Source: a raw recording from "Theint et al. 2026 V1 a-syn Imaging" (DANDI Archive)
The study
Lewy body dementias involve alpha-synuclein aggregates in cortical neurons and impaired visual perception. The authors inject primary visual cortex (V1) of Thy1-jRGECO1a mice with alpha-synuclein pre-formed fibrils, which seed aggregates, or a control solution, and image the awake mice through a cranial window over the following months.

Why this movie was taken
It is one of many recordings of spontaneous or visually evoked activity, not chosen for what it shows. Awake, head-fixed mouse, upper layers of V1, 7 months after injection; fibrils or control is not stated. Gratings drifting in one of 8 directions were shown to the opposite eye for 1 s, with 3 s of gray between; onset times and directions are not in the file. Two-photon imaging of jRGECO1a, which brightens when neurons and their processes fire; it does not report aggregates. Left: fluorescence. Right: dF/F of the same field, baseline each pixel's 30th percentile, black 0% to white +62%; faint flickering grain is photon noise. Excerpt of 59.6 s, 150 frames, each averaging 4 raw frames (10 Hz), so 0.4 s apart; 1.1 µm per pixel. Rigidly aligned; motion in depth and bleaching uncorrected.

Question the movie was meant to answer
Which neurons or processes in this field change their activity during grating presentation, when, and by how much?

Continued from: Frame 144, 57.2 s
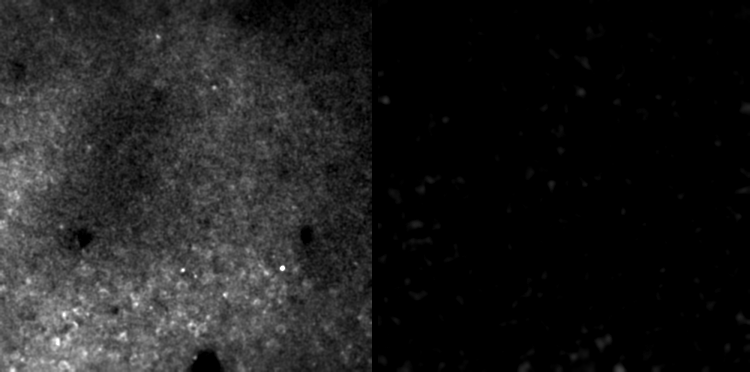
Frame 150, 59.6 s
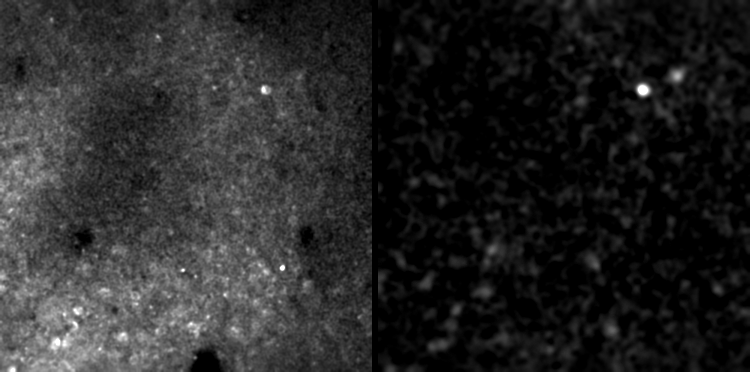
Pyramidal cells keep firing in brief turns, and the excerpt ends with a strong burst in one upper-right soma. As dF/F partly recovers at 57.6 s, two touching cells right of the dim patch and one at the left edge light up. The pair is lost by 58.0 s even as diffuse dF/F rises, so calcium clearance is the likeliest reason. A ring-shaped soma near the brightest compact spot strengthens to 58.4 s while the lower field darkens, which favours spiking.

Its loss coincides with another field-wide drop at 58.8 s, of about 4%. Rings stay visible and the compact spots do not dim appreciably, so quieter neuropil is likelier than lost light or movement.

The upper-right soma then rises from 59.2 s to beyond the display ceiling at 59.6 s, to a neuropil-corrected dF/F of about 120%, the largest somatic signal of the excerpt, and its body brightens strongly in the fluorescence. Diffuse dF/F rises only modestly, so repeated spikes are likely. A neighbour joins weakly. The same soma lit up at 0.0, 8.4, 20.0 and 52.0 s, all close to multiples of 4 s, so it is probably grating-responsive; onset times and directions would be needed to show tuning.

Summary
V1 pyramidal neurons fired mostly in brief turns, with small, changing sets active at once. Each spike lets calcium in, jRGECO1a brightens, and the signal fades within about a frame as calcium is cleared. One left-edge neuron differed: it held its signal from 11.2 to 12.8 s and returned near 14, 16, 20, 24, 28 and 36 s. Firing was sparser from about 40 to 47 s but still included strong single bursts (42.0, 45.2, 46.4 s), and the excerpt ended with the largest somatic signal, in an upper-right soma.

The whole field also brightened and dimmed together by up to about 14%. Compact bright spots and vessel gaps did not follow these changes, and cell bodies stayed sharp at most drops (3.2, 18.4, 28.8, 48.8 s), so most are probably changes in neuropil activity, not movement or light loss. Brief real depth shifts are likely near 10.0, 36.4-37.2 and 56.4-56.8 s. Why the neuropil falls, by inhibition or loss of input, the sensor cannot tell.

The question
The movie answers this better than single frames suggest. Although onset times are missing, field fluorescence has its strongest rhythm at 4.0 s, the stimulus cycle. It peaks 0-0.4 s after each multiple of 4 s on this clock and is on average about 5% lower 0.8-1.6 s after it. All four other grating recordings examined show the same 4 s peak at nearly the same time in their own clocks; a spontaneous recording from this mouse does not. The gratings therefore probably drive part of the neuropil signal, as in other V1 work [PMC5519560].

Single cells follow the beat too. The left-edge neuron averages about 30% dF/F in the 1.2 s after the beat against 5-10% otherwise, and peaks near 70%. The final upper-right soma (0.0, 8.4, 20.0, 52.0, 59.6 s; about 120% at the end), the cell below the right vessel gap (20.0, 48.0 s) and the cell at the rim of the dim patch (4.4, 16.8, 28.4, 48.4 s) also do. About a fifth of active sites follow 4 s, against 0-3% at other periods. Many are weak, and a small movement locked to the stimulus is not fully excluded for those. Strong events off the beat, such as the bottom-left soma at 34.0 and 47.2 s, may be spontaneous. Direction tuning, exact latency and any effect of fibrils cannot be judged.

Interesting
1. The left-edge neuron responded near almost every beat from 8 to 36.8 s, then was only weak. Firing on most cycles suggests broad tuning or high excitability; cortical neurons were hyperactive after fibril seeding in another study [PMC8643497], but this mouse's treatment is unknown. Locking: confident; cause: unknown. Test: align to directions, track the cell across sessions and stain for aggregates.

2. Several compact spots stay bright throughout and ignore the field-wide changes. They are probably lysosomal sensor accumulations, known for jRGECO1a [PMC4846379]; lipofuscin is possible. Persistence: confident; identity: a guess. Test: emission spectra and lysosomal staining.

3. The locked sites fall into two groups, one peaking 0.3-1 s after the beat and one 2.5-4 s after it. These could be cells driven during the grating and cells firing in the gray period or early in the next grating, or structures moving in and out of focus with a movement on each trial. Low confidence. Test: a calcium-insensitive reference channel with stimulus, pupil and running records.

